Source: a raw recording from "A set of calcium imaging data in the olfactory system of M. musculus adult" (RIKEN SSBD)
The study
Two-photon GCaMP imaging in living adult mice at several levels of the olfactory system (sensory neurons, their axon terminals, mitral/tufted cells), comparing activity during nasal airflow and during odors at several dilutions.

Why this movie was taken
It is one trial of a concentration series (1:100, 1:300, 1:900, 1:2700 and a no-odor blank). Mouse tracheotomized; GCaMP3 in mitral/tufted cells, inferred to be dendrites in glomeruli. Odor name and dilution are inferred from the label 'Oca100'. Artificial sniffing, one cycle per 0.6 s (inferred). Both panels show the same 509 x 24 µm strip, 0.66 µm per pixel, enlarged 3x. Top: fluorescence (gray). Bottom: dF/F against the mean of 48-53 s, 4 µm blur: black no change; red, yellow, white increasing; blue, cyan decreasing. 207 frames, 0.106 s apart, each the mean of 3 scans, from 48.0 to 69.8 s of a 73 s recording. Odor onset about 55 s is inferred, not recorded; offset unknown. No motion or bleaching correction, so movement or focus drift can also change dF/F.

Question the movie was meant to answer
Does fluorescence along the strip change during the odor trial, and if so where, when, in which direction, and in step with sniffing or not?

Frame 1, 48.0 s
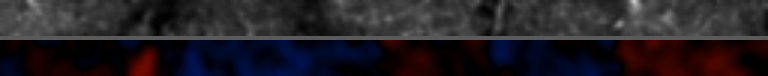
Mitral and tufted cells, the output neurons of the olfactory bulb, each send an apical dendrite into a glomerulus, where it branches into a tuft and receives glutamate from the axons of sensory neurons that share one odorant receptor. Local periglomerular and short-axon cells shape that input, largely through inhibition, so an odor can excite some glomeruli and suppress others. GCaMP3 brightens as calcium enters the tufts. Because the mouse is tracheotomized, nasal airflow is set by the artificial sniff rather than by breathing. In other work, airflow alone can drive sensory neurons, some of which are mechanosensitive, so the trial can ask how octylamine, probably at 1:100, alters an already rhythmic input.

At this moment the tissue is in its pre-odor state. Finely mottled neuropil, probably several glomeruli, is broken by dark gaps that may be vessels or less labelled tissue. Calcium signal is slightly above its baseline average in the stretch at one end and below it in two broad stretches nearer the middle. These weak regional differences could reflect sniff phase or spontaneous activity, but one frame cannot show rhythm. The strongest small increase borders a dark gap, where slight movement could mimic activity.

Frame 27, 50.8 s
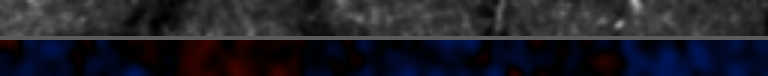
The mitral and tufted cell tufts are already pulsing before the odor, at the pace of the artificial sniff. The far-end, middle and opposite-end neuropil brightens together about every 0.6 s, with rises near 48.7, 49.3, 49.9 and 50.5 s and lows between them; most of the strip is weakly raised near 49.4 s and mostly below average by 50.3 s. The swings are largest, about 10% either way, in the middle stretch between two dark gaps. No region holds a lasting rise or fall across these 2.8 s, so the regional differences at 48.0 s were moments in this cycle rather than lasting differences between glomeruli.

The stretch on the other side of the middle one peaks about 0.13 s after it in each cycle, which is why it is raised at 50.8 s while the far end is low. Such fixed lags fit separate sensory inputs with their own sniff timing better than a whole-field focus shift. In other work, nasal airflow drives this rhythm mainly through pressure-sensitive sensory neurons [PMC8007577]. The thin process beside a dark gap brightened briefly around 49.0 s; a rise confined to so sharp an edge may be movement rather than calcium. An odor response must exceed, outlast or reshape this rhythm.

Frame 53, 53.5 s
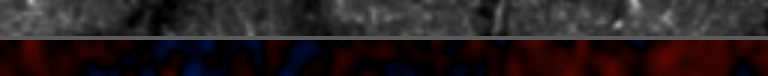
The mitral and tufted cell tufts keep pulsing with the sniff, and one glomerulus-sized stretch gives an unusually large pulse before the inferred odor onset. The middle stretch, roughly 105 µm long between two dark gaps, rises at about 51.2, 51.7, 52.3, 53.0 and 53.5 s; its 51.7 s pulse is the strongest so far, while the far-end domains beyond the thin process skip most of theirs, and it is slightly below average again by 52.1 s. In other work the median mouse glomerulus is about 78 µm across and the largest reach about 158 µm [PMC12686850], so this could be one large glomerulus. A rise that fills one domain and stops at its borders, at its due time in the cycle, fits airflow-driven sensory input to one set of tufts better than movement.

The neighbouring stretch between the other dark gaps seems to go the opposite way, raised at 50.8, 52.6 and 53.1 s when much of the strip is falling. It pulses at the same rate but peaks about 0.13 s later, so it is delayed rather than opposed; a later sensory input or slower local circuit could do this. By 53.5 s the strip is near the top of another cycle, with weak rises strongest toward the far end.

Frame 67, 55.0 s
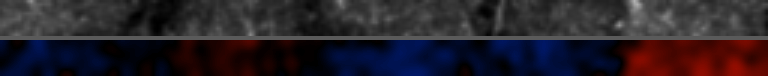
The tufts at the far end of the strip, beyond the short bright process, gain calcium signal together at 55.0 s, and this could be the start of an odor response. They were near baseline at 54.8 s. Now roughly 95 µm of neuropil is raised up to the strip's edge, brighter in raw fluorescence too, with its border close to that process, while the adjoining stretch is slightly low. Odor-driven glutamate release from one receptor's axons would probably fill a glomerulus this way. The rise also comes at a low point of the airflow rhythm, when the rest of the far-end and middle neuropil is falling, so it is not simply another airflow pulse. Still, the onset time is inferred, and the rise is only about as large as the strongest pre-odor swings.

The middle stretch does what the sniff rhythm predicts: low at 54.5 s, raised at 54.8 s and low again at 55.0 s, one more cycle of the pulses it has made since 48 s. So fast a reversal fits a short burst of airflow-driven input followed by calcium clearance.

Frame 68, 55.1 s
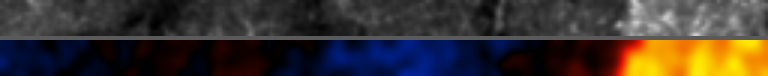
The tufts at the far end of the strip are now strongly activated, so the weak rise at 55.0 s was the start of a real calcium response. In about 0.1 s their signal climbs far beyond any earlier fluctuation, across roughly 95 µm up to the strip's edge. The same mottled features brighten in place, so calcium entry explains this better than movement. The timing fits octylamine reaching sensory neurons of one receptor type, though onset is inferred and a single rise cannot show sniff-locking.

Glutamate from their axons probably depolarizes many tufts together, with calcium entering through NMDA receptors and voltage-gated channels. In other work, gap junctions and glutamate spillover help synchronize mitral cells sharing a glomerulus, which could contribute here. The abrupt border at the bright process probably marks the glomerulus's edge.

The rest of the strip stays near baseline. The middle stretch remains slightly low, as at 55.0 s, too weak to call inhibition.

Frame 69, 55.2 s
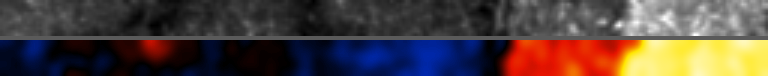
A second group of mitral and tufted cell tufts has joined the response, about one frame (0.1 s) after the first. Roughly 80 µm of neuropil beside the first domain goes from baseline to a clear calcium rise, with its mottled texture brightening in place, while the first domain climbs further. The newcomer rises fairly evenly along its length, with no front advancing from the shared border, so it is probably a separate glomerulus with its own sensory input. Before the odor it also pulsed slightly later than the first with each sniff, by about 0.06 s, so a small fixed delay between their inputs could contribute; excitation relayed from the neighbour remains possible.

The thin process in the dark gap lies at this second domain's outer edge. Beyond it, the middle stretch has been falling since its 54.8 s pulse. The fall began as the ordinary low phase of its sniff rhythm, but it is now slightly deeper than any earlier trough, just as its neighbours light up. That could be the start of suppression, though one frame beyond the usual range is weak evidence. A small spot also brightens at the far dark gap, over a thin process there, too briefly so far to interpret.

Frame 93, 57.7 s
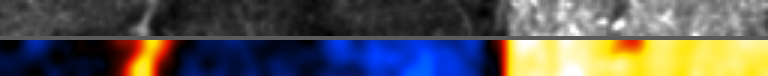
The strip's mitral and tufted cell tufts now separate into sustained, transient and suppressed responses. The first domain peaks by 55.8 s and then pulses with every sniff on a slowly falling level, with troughs at 56.2, 56.8 and 57.3 s. The second climbs in sniff-timed steps, reaching the first's relative level by 57.3 s. A weakly responsive notch persists between them, supporting two glomeruli.

The stretch between the distant process and the middle stretch answers only the first two odor sniffs: it peaks at 55.5 s, dips, peaks again at 56.0 s at about 25% above baseline, and by 57 s lies below baseline with its airflow pulses almost gone. Its start, a little after its neighbours', matches its later sniff phase. Local inhibition or rapid adaptation of its sensory input could cut it short.

The middle stretch misses its next airflow pulse, sinks to about 24% below its average by 56.7 s and stops pulsing. Losing its rhythm as well as its brightness points to real suppression rather than drift. Local inhibition could cause it; so could reduced glutamate from its sensory axons, which in other work accompanies nearly all such suppression [PMC8059884].

The spot at the far gap grows into a lasting rise along a thin process, possibly a dendrite, rising slowly without sniff pulses. A second fine process beside the suppressed stretch stands out only because the neuropil around it darkens more.

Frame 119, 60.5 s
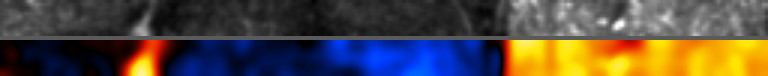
The first glomerulus's mitral and tufted cell tufts keep pulsing with each artificial sniff while their response persists. Their calcium peaks at 58.2, 58.8, 59.4 and 60.1 s, with troughs at 58.0, 58.6, 59.1, 59.8 and 60.4 s, and is recovering again at 60.5 s. Five successive troughs about 0.6 s apart carry on the pre-odor rhythm with much larger swings, so its sensory axons probably release glutamate in bursts, one per sniff. The peaks sink slightly over these seconds, as adaptation of that input would produce.

The second glomerulus is highest near 57.6-58.3 s, when its pulses are shallow on a high plateau; slow calcium clearance, summing inputs or a nearly saturated indicator could flatten them. It then declines with deeper, clearer pulses that dip at nearly the same moments as the first's, so both still follow one airflow drive. Its input may be adapting or meeting growing inhibition.

The middle stretch stays about 24% below baseline with no visible pulse, even though the airflow still drives its neighbours. Blocked or lost sensory drive would do this more simply than focus drift. The distant thin process is highest near 58.8 s and then weakens, especially in its upper part, without following the sniff, so it probably integrates different or slower input.

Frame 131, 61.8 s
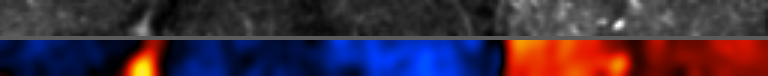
The first glomerulus's mitral and tufted cell tufts are losing their calcium response. After sniff pulses at 60.6 and 61.2 s, with a trough at 61.0 s, the far-end domain falls steeply to its weakest level since activation, and raw fluorescence dims too. The pulse due near 61.8 s does not appear. A deep inter-sniff trough therefore looks less likely than loss of the odor drive or abrupt adaptation. In every odor trial of this strip, from 1:100 to 1:2700, this domain ends about 6.5 s after it begins, which suggests that the odor is being switched off.

The second glomerulus changes its timing. It pulses with the first at 60.6 s and falls with it to 61.0 s, but manages only a small shoulder when the first peaks at 61.2 s, then rises to its own peak at 61.5-61.6 s while the first drops. Its drive has moved by roughly half a sniff cycle, so odor and airflow probably now reach its tufts at different moments, or inhibition delays them. This opposition argues against shared movement.

The middle stretch stays suppressed and without pulses, and the distant thin process stays raised; neither follows the fading excitation.

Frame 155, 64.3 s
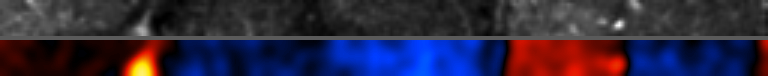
The first glomerulus has stopped responding, while its neighbour is still driven by each sniff. The far-end mitral and tufted tufts reach near-baseline at 62.2 s, fall below it by 62.6 s and stay there. More than three sniff cycles pass with hardly a ripple, so the odor response has ended and even the airflow rhythm seen before the odor is lost for now. Odor removal would end the excitation; adapted sensory axons, lingering inhibition or afterhyperpolarization could then hold the tufts down, whereas drift would not by itself silence a rhythm.

The second glomerulus pulses regularly, peaking at 62.2, 62.7, 63.3 and 63.9 s and reaching its lowest point so far at 64.3 s, with each pulse smaller than its early ones. The 0.6 s spacing matches the pre-odor rhythm, but the pulses now fall about half a cycle away from their pre-odor timing, when this domain peaked together with the opposite end. These swings continue after the first falls silent, so mutual inhibition is not needed to explain them. If the odor has ended, slow odorant clearance or higher receptor sensitivity could prolong its drive and shift its timing.

The middle stretch remains suppressed and without pulses despite the first glomerulus's silence, so that glomerulus alone probably does not sustain it. The distant process also stays raised.

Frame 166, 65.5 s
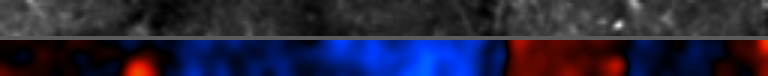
The second glomerulus's mitral and tufted cell tufts keep pulsing at the artificial sniff rate while their response fades. Their calcium is low at 64.3, 64.9 and 65.5 s, about 0.6 s apart, with peaks near 64.5 and 65.1 s. Each pulse rises within 0.1-0.2 s and falls more slowly, as expected if a burst of glutamate from sensory axons is followed by calcium clearance and GCaMP3 decay. Raw fluorescence brightens across the same domain. This continues the regular series running since the odor response faded, so sniff-locking is well supported, though there is no airflow record. The second peak is lower and the last trough deepest, so sensory drive is probably weakening through odor clearance or adaptation.

The first glomerulus, still slightly below baseline, begins to ripple again: it rises a little at 64.8 and 65.5 s, exactly when its neighbour is low, at the time in the cycle when it pulsed before the odor. Its airflow drive may be returning as adaptation or inhibition lifts, while the neighbour is still paced by something later in the sniff. Opposite swings in two adjoining domains argue against movement.

The middle stretch stays suppressed with no pulse of its own. The distant thin process now dims steadily, without pulses, so its calcium is probably clearing.

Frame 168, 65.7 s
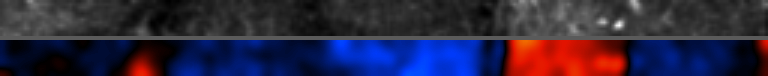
The second glomerulus's mitral and tufted cell tufts fire another calcium pulse, on schedule for the artificial sniff. From the 65.5 s trough, calcium starts to rise at 65.6 s, most clearly near the outer border and in a few patches, and fills the domain by 65.7 s as the raw neuropil brightens in place. This follows the peaks near 64.5 and 65.1 s by one sniff cycle each, strengthening the case for sniff-locking, still without an airflow record. Each sniff probably triggers another synchronized burst of glutamate from sensory axons. The patchy start may reflect tufts recruited at slightly different times, but noise over one frame could look the same. The pulse is again a little lower than the one before, so drive persists while steadily weakening.

The first glomerulus swings the other way: nearly at baseline at 65.5 s, it sinks clearly below it by 65.7 s as its neighbour brightens. The two domains therefore share the rate but not the timing, as separate sensory inputs would, and as whole-field movement would not. The middle stretch stays suppressed without a pulse. The distant thin process remains weakly raised and keeps fading.

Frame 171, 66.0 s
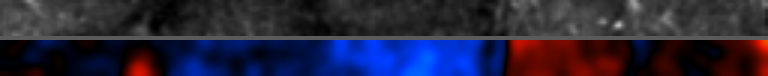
The second glomerulus's mitral and tufted cell tufts finish this calcium pulse. Their signal holds high through 65.8 s, then falls across the whole domain by 66.0 s to a weak level still above baseline. The fall comes when the artificial sniff cycle predicts it, probably as glutamate release ends, calcium is cleared and GCaMP3 decays.

As it fades, the first glomerulus rises in its own turn: patches reach baseline at 65.9 s, and much of the domain is weakly raised at 66.0 s, most at the strip's far edge. This comes about 0.6 s after its small rise at 65.5 s, so it is the next beat of a returning sniff rhythm, half a cycle out of step with its neighbour, and the first to climb above baseline since its odor response ended. A forked process stands out as it rises, while the bright spots beside the second domain dim; these opposite changes follow the two domains' own rhythms, so a focus shift is not needed. Recovery from inhibition or adaptation could let airflow drive the first glomerulus again.

The middle stretch stays suppressed without pulsing. The distant process is only weakly raised and still fading.

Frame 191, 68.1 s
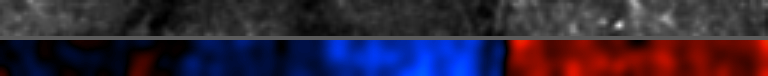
The second glomerulus's mitral and tufted cell tufts keep pulsing with every sniff on a falling baseline. Calcium peaks at 66.3, 66.9, 67.5 and 68.1 s, each pulse a little weaker, with troughs between them that sink to near baseline by 67.9 s. Residual odor or airflow probably still triggers glutamate release from sensory axons, with less calcium carried over between pulses.

The first glomerulus is pulsing too, weakly and on a slowly rising level. Its rises at 66.1, 66.6 and about 67.2 s fall in its neighbour's troughs, so the two alternate. Near 67.7 s its rhythm flattens, and at 68.1-68.2 s it rises across its whole width together with its neighbour, so its timing has moved by roughly half a sniff. The neighbour's beat made the same kind of move as the odor response faded. Airflow may now drive both through sensory axons still altered by the odor, or inhibition may be delaying both; the change in timing itself cannot come from focus drift.

The middle stretch stays suppressed without pulsing. The distant thin process fades to baseline near 67 s and is beginning to brighten again by 68.1 s, so its slow calcium changes follow neither glomerulus.

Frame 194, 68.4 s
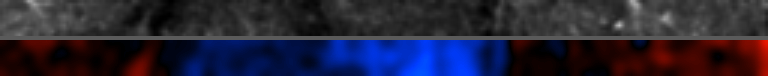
The second glomerulus's mitral and tufted cell tufts complete another calcium pulse, falling steadily from the 68.1 s rise to near baseline by 68.4 s, with one patch slightly below. The low point comes about one sniff cycle after the 67.9 s trough, so airflow or residual odor probably still drives brief glutamate release, followed by calcium clearance and GCaMP3 decay.

The first glomerulus falls too, but later and less completely: it holds its rise through 68.3 s, and at 68.4 s patches and the strip's far edge stay weakly raised, so its tufts may clear calcium more slowly or receive later input. Its forked process remains clear while the signal drops, so the shared rise was not a focus shift.

At the opposite end, neuropil goes from slightly low to weakly raised by 68.4 s. The size matches its pre-odor pulses, and so does the timing: this end has stayed close to the original sniff rhythm. Before the odor the far-end domains peaked with it; now they peak when it is low. Their drive, rather than the airflow, has therefore shifted within the cycle.

The middle stretch stays suppressed. The distant thin process, which had faded, is brightening again.

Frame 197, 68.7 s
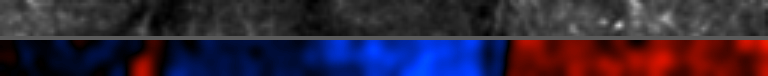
The mitral and tufted cell tufts of both far-end glomeruli pulse together. They are still near their low point at 68.5 s; then calcium rises across both domains within one frame at 68.6 s and is slightly stronger, mainly in the first, at 68.7 s. The shared rise comes one sniff cycle after the one at 68.1 s, so airflow probably again triggers glutamate release from both sets of sensory axons. The first glomerulus was silent after its odor response, then pulsed in its neighbour's troughs, and now beats with it, perhaps as inhibition or adaptation of its sensory input wears off. The rise stays far below the odor peak and is about as large as pre-odor pulses. In the no-odor trial both domains pulse at this size throughout, so airflow alone could drive it; what the odor seems to have left behind is the changed timing.

Neuropil brightens in place up to a sharp border, favouring calcium over movement. The opposite end slips from weakly raised to slightly low meanwhile, keeping its own sniff phase. The middle stretch stays suppressed without sharing the pulse. The distant process continues to brighten slowly.

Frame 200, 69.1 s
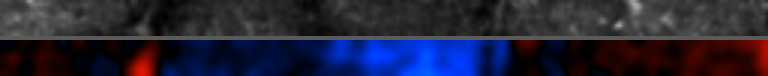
The mitral and tufted cell tufts of both far-end glomeruli end their shared pulse, the second glomerulus ahead of the first. The second's calcium already dips through much of its domain at 68.8 s and is near baseline by 69.1 s, with one patch slightly below. The first holds most of its signal until 69.0 s, then drops abruptly to a weak rise, its far edge still clearly raised. The low point follows the previous one (68.4-68.5 s) by about one sniff cycle, as expected if airflow-driven glutamate release stops and calcium is cleared. The first's lag repeats its incomplete fall at 68.4 s, so its sensory input probably arrives later or lasts longer, or its tufts clear calcium more slowly.

The opposite end again becomes weakly raised as the pulse ends, as it did at 68.4 s. All three regions peaked within about 0.1 s of each other before the odor, so the opposition is a difference in sniff phase that developed during the trial; sniff-linked tilt should have opposed them from the start. The middle stretch stays suppressed without following the pulse. The distant process reaches a small second maximum near 69.0 s.

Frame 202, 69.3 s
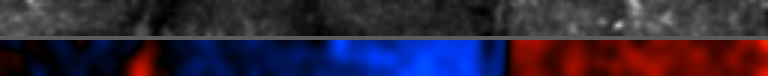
The mitral and tufted cell tufts of both far-end glomeruli start another shared calcium pulse. Their signal rises at 69.2 s, still patchy in the second glomerulus, and fills both domains by 69.3 s, with the second's outer border now among the strongest parts. Rises at 68.1, about 68.6-68.7 and now 69.2-69.3 s fit the 0.6 s artificial sniff, so each airflow cycle probably triggers glutamate release from both sets of sensory axons. Both begin to rise in the same frame, so the first glomerulus's slower falls could reflect longer-lasting input, a later peak of input or slower calcium clearance.

The opposite end goes from patchily raised to slightly low, the third time it has opposed the pulse. It is keeping the sniff timing it had before the odor, so the repetition supports opposite-phase activity in separate inputs over tilt. The middle stretch stays suppressed right up to the sharp border, without sharing the pulse, and the distant process, still raised, starts to fade again.

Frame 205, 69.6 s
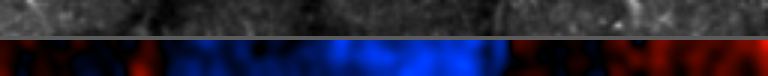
The mitral and tufted cell tufts of both far-end glomeruli end another shared pulse, and the first glomerulus again trails its neighbour. The second's calcium is highest at 69.3 s, already declines over much of its inner part at 69.4 s and nears baseline by 69.6 s, with small patches slightly below. The first still climbs at 69.4 s, then falls to a weak rise with its far edge clearly raised. This low phase follows the 69.1 s trough by about one sniff cycle, supporting airflow-driven glutamate release followed by calcium clearance. Because the first peaks a frame later, as it did near 68.2 and 68.8 s, its input probably peaks later; slower clearance could add to the lag.

The opposite end turns weakly raised as the pulse ends, as at 68.4 and 69.1 s, again in its original sniff phase. The middle stretch stays suppressed throughout, without pulsing; it has lost the airflow rhythm that still reaches the regions on both sides, as slow inhibition or lasting loss of sensory input would predict. The distant process is weakly raised and fading.

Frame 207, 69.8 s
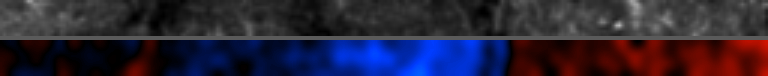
The mitral and tufted cell tufts of both far-end glomeruli begin one more shared calcium pulse as the clip ends. They pass through their low point at 69.7 s, when the second glomerulus sits near baseline and the first keeps only a weak rise. By 69.8 s calcium is up across both domains, a fast rise as expected when airflow triggers a burst of glutamate from sensory axons. It comes about 0.6 s after the 69.2 s rise, continuing a beat of the same period as before the odor, so sniff-locking in both is well supported, though the airflow record is still missing. With the strong odor response over, airflow probably drives most of this, perhaps with residual octylamine.

The opposite end slips from its own peak at 69.7 s back to baseline as the pulse starts, still in its original sniff phase. The middle stretch stays about 24% below baseline up to its sharp border, with no pulse. Bleaching or drift would dim a rhythm, not erase it in one region alone, so suppression is the better reading; whether inhibition or lost sensory input causes it cannot be told here. The distant process is weakly raised and still fading.

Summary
Mitral and tufted cells extend dendritic tufts into glomeruli, where sensory axons sharing one receptor release glutamate and local interneurons adjust the response; GCaMP3 reports the resulting calcium. From 48 to 54.8 s the tufts along the strip pulsed about every 0.6 s, most strongly in the middle stretch, probably driven by airflow. The far-end glomerulus began rising at 55.0 s and was strongly active by 55.1 s; its neighbour, probably a second glomerulus, joined at 55.2 s and reached a similar relative level by 57.3 s. The stretch on the other side of the middle one answered only two sniffs, at 55.5 and 56.0 s, then fell below baseline. The middle stretch sank to about 24% below baseline by 56.7 s, and its rhythm disappeared to the end. The first glomerulus pulsed with each sniff until 61.2 s, was slightly below baseline and nearly silent by 62.6 s, and rippled again from about 64.8 s. The second kept pulsing on a falling level, shifted by roughly half a cycle. From 68.1 s both pulsed weakly together. A distant thin process brightened slowly, without pulses.

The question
Yes. Two adjoining far-end domains increase from 55.0-55.2 s, one ending near 62 s and the other fading later; one stretch rises for two sniffs; the middle stretch decreases and is still low at 69.8 s. The excited domains and the pre-odor neuropil pulse in step with a 0.6 s cycle; the suppressed stretch loses that rhythm, and the distant process never shows it. There is no airflow record, but the steady period across many cycles makes sniff-locking very likely. In the no-odor trial of the same strip the large rises and the lasting suppression are absent, so odor is the likely cause. That trial does show a smaller, reversible dip in the middle stretch and a weak rise in the second domain at about 55.5-61.5 s, so residual odor or a flow change at the valve may contribute a little.

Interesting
First, the neighbouring glomeruli end their responses at different times. At every dilution the first stops about 6.5 s after it starts, which suggests odor offset; the second outlasts it at 1:100 to 1:900 but falls with it at 1:2700. Slow clearance acting on a sensitive receptor would explain this. I am confident of the difference, less of its cause; imaging sensory axon terminals across dilutions would show whether it starts in the input.

Second, the middle stretch loses its airflow rhythm as well as its brightness, with no comparable loss in the no-odor trial, and at 1:2700 most of the rhythm returns after the odor. This is real suppression rather than drift or bleaching, with high confidence. Its cause is open: local inhibition, or less glutamate from its sensory axons, which in other work accompanies nearly all such suppression [PMC8059884]. Imaging glutamate there, with local GABA receptor block, would separate them.

Third, odor changes when tufts pulse within the sniff. The opposite end keeps close to its timing, but the second glomerulus shifts by about half a cycle as the odor response fades. The first resumes near its old timing, alternating with its neighbour, then joins the neighbour's timing near 68 s, lagging it by about one frame. The second's shift recurs at 1:300 and 1:900 but not without odor. I am confident of the shift, not of its mechanism, which could be lingering odor, altered sensory neurons or inhibition. Faster imaging with recorded airflow would test these.

